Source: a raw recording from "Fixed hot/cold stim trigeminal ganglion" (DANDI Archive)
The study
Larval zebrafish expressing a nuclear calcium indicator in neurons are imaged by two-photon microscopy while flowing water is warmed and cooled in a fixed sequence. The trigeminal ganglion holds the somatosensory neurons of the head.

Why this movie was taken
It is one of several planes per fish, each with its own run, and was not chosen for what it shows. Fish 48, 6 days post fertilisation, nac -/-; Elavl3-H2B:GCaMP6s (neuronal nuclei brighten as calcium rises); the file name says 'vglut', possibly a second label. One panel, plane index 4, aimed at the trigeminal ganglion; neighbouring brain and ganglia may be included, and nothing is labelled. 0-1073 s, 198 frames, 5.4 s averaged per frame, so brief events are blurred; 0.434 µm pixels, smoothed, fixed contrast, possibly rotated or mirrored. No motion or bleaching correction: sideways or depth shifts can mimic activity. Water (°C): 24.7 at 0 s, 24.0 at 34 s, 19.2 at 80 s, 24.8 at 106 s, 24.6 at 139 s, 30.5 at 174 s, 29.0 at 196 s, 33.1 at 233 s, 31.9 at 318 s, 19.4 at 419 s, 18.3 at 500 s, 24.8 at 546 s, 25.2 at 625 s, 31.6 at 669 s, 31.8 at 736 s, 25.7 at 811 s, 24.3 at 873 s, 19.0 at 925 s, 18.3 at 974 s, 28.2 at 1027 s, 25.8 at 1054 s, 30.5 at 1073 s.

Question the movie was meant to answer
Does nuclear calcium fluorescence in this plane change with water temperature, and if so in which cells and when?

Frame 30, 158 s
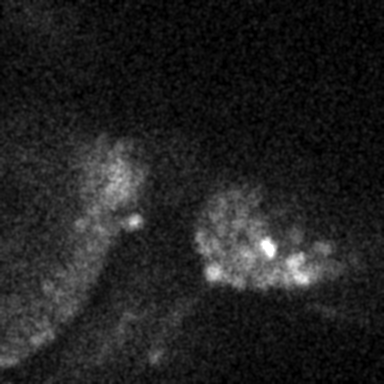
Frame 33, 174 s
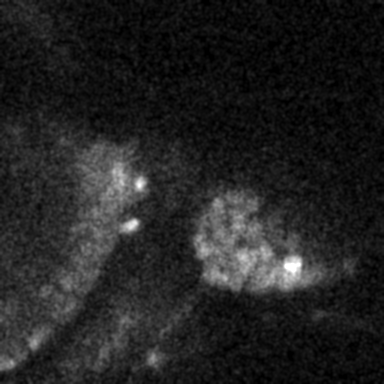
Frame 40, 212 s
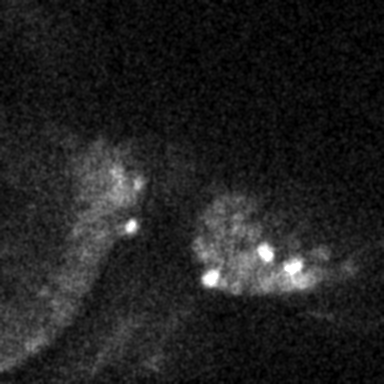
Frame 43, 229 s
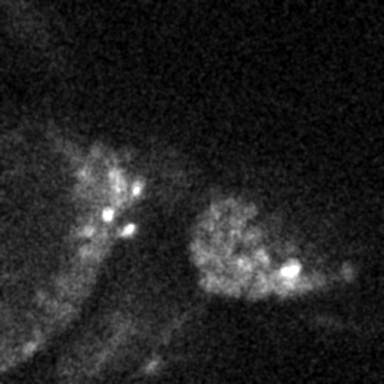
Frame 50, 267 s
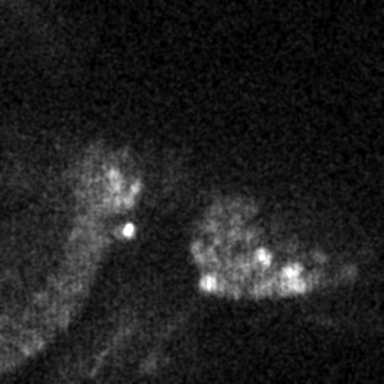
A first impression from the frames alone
A small set of ganglion neurons bursts together, mostly during warming or heat but once strongly near 19 °C. Seen: the corner and gap-side nuclei go from unremarkable to very bright within one frame at 158, 212 and 643 s, are bright again at 267, 419 and 1073 s, and are accompanied by nuclei near the tip of the tapered end. Neighbouring nuclei keep their arrangement. The 414-419 s burst occurs near the coldest water. Established: somatosensory ganglia mix heat, touch and polymodal neurons, and sensory neurons are not expected to be strongly coupled in healthy tissue. Inference: a shared peripheral trigger such as self-movement, a flow pulse or a noxious thermal threshold is likelier than independent heat gating. Small tissue jumps noted at 158, 643 and 1002 s favour movement for some bursts, but other bursts had no jump. Coupling within the ganglion is a more speculative alternative.

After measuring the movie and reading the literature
Ganglion cell group fires together, mostly during warming
In the presumed head sensory ganglion of larval zebrafish, a small set of neurons lights up together for a few seconds in nearly every stretch when the water is hot and getting hotter, and now and then in cold water; whether heat, the fish's own struggling or both drives them was not settled.

The decisive test, tail tracking or paralysis, cannot be run here, and one test went against the first reader's favoured cause: in the main movie, tissue away from the bursting cells moves no more at bursts than in other frames of matched temperature state (p 0.43). The observation stands; its cause is open.

What is seen: four of 30 registered nuclei brighten together for one or two frames, 12 times. All four join in 5 bursts, at least three in 10, only two in 2. Neighbours keep their places and brightness, which a focus shift would not give. A group picked blind from the first half of the movie is exactly these four and remains correlated in the second (0.67, p < 0.001); picking from the second half found another correlated group instead. The adjacent bright cell is a sustained heat cell.

Similar brief-burst groups appear in three of five other movies: another plane of this fish, and two further fish. One of those, fish 45, is weak because tissue moved and split-half agreement failed in one direction. Two fish show no such group in the plane imaged. Across the four positive movies, bursts fall in 18 of 20 stretches of hot warming, 1 of 13 of cool warming, and 3 of 12 of cool cooling. They also come on hot plateaus, with no fixed threshold.

Movement-driven touch or polymodal afferents remain the leading explanation, at about 50%. Fifteen of 48 bursts coincide with unusual displacement, where 4.8 are expected, and temperature-matched displacement is raised in two of four movies. Surrounding image pattern is disturbed at bursts at p 0.005-0.058. Against it, 33 of 48 bursts have no unusual displacement, two movies fail the matched test, and many displacements carry no burst. Brief movement is nearly invisible after averaging, so absence says little. Direct gating by rising heat is the main rival, about 28%. A valve pulse is less likely: beyond shared temperature, burst times coincide across fish in only one of five pairs, uncorrected. Coupling has little support but is not testable at 5.4 s, because averaging can make sequential firing look simultaneous. Nothing shows whether cells or muscles act first, or whether these are trigeminal or neighbouring lateral line cells.

The record does not mention these bursts and no source paper was found. The nearest opened paper reports correlated neighbouring neurons in neonatal mouse trigeminal ganglion without a stimulus. What is left as new is a recurrent brief-burst group tied to hot warming in three of five fish, with movement not excluded. Such cells should not be classed as heat sensors until movement is recorded.

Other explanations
1. Direct gating by hot, rising temperature (rate-sensitive heat or polymodal nociceptors), movement being a consequence (about 0.28). For: 18 of 20 hot-warming stretches; main movie's matched displacement null. Against: repeated brief bursts at constant 31-32 °C, three bursts at 19.7-20.6 °C, no fixed threshold. 
2. Flow or valve pulse (about 0.1). For: hot-warming times shared across movies. Against: given temperature state, coincidence of burst times between fish is no more than chance in 4 of 5 pairs (p 0.44, 0.08, 0.59, 0.11) and p 0.039 in one, uncorrected; 12 of 13 cool-warming stretches have none. No valve log. 
3. Coupling within the ganglion (about 0.04). Against: A lies across the ganglion from D and E, membership varies, nuclei between stay dark. Not testable at 5.4 s. 
4. Shift or depth artefact (about 0.04). For: displacement at some bursts. Against: rises limited to the same round nuclei among still neighbours. 
Remainder: mixtures or other. Lateral line or facial afferents next to the trigeminal cells are possible in any case; nothing is labelled.

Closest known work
Nearest opened: PMC9522796 (passages), spontaneous activity in neonatal mouse trigeminal ganglion ex vivo. Same: a small percentage of mostly close neurons is correlated, mechanosensory-sized. Differs: no stimulus, no recognisable synchrony for most active cells, cell-intrinsic origin suggested. Left as new: a recurrent brief-burst group in a live fish ganglion tied to hot warming. 
PMC13121368 (passages): larval zebrafish trigeminal region showed the greatest activity rise to acoustic startle stimuli. Differs: region level, no thermal stimulus, no cell group. 
PMC4179717 (passages): central gating of touch input during self-movement in zebrafish embryos. Differs: spinal interneurons, not ganglion. 
PMC3145979 (abstract only): electrically coupled nose-touch neurons in C. elegans. 
PMC5106201 (abstract only): modality subsets of mouse sensory neurons with GCaMP. 
From memory, untested: coupled activation of mouse sensory neurons after injury; zebrafish heat-evoked swimming circuits; the ids tried were not open.

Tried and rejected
Displacement measured on the ganglion itself linked strongly to bursts, but bright cells pull that registration (frame 119: 3.1 px in ganglion, 1.1 px in brain), so it is discarded. Regions free of burst cells, without temperature matching, gave for the main movie p 0.05 (brain), 0.14 (upper ganglion), 0.02 (lower fibre); a repeat in a check gave brain p 0.07, and matching removed it (0.43). Unmatched p values for the other movies (<0.005, <0.005, 0.036) weaken likewise to 0.0004, 0.032, 0.28. Event lists differ by method: automatic detection on the group trace gives 11, 8, 15, 9; the lists used for rates and matched tests have 12, 8, 15, 13, adding early bursts of rec_16127433 seen before its displacement and the two-cell burst at 741 s. Groups in a check were selected by co-activity, so their within-group r (0.58-0.83) is circular; split-half values in a check replace it. In the other movies no lead was found: displacement peaks in the burst frame in two movies, one frame before it in the main movie and one frame after it in rec_16127433. Data handling: each is a single plane, so no depth projection; averaging 13 raw frames could make cells firing seconds apart look simultaneous and hides brief movement; saturation (9,899 pixels at 255) makes peaks lower bounds; the excerpt drops only 2 of 2576 raw frames and cannot create the pattern.

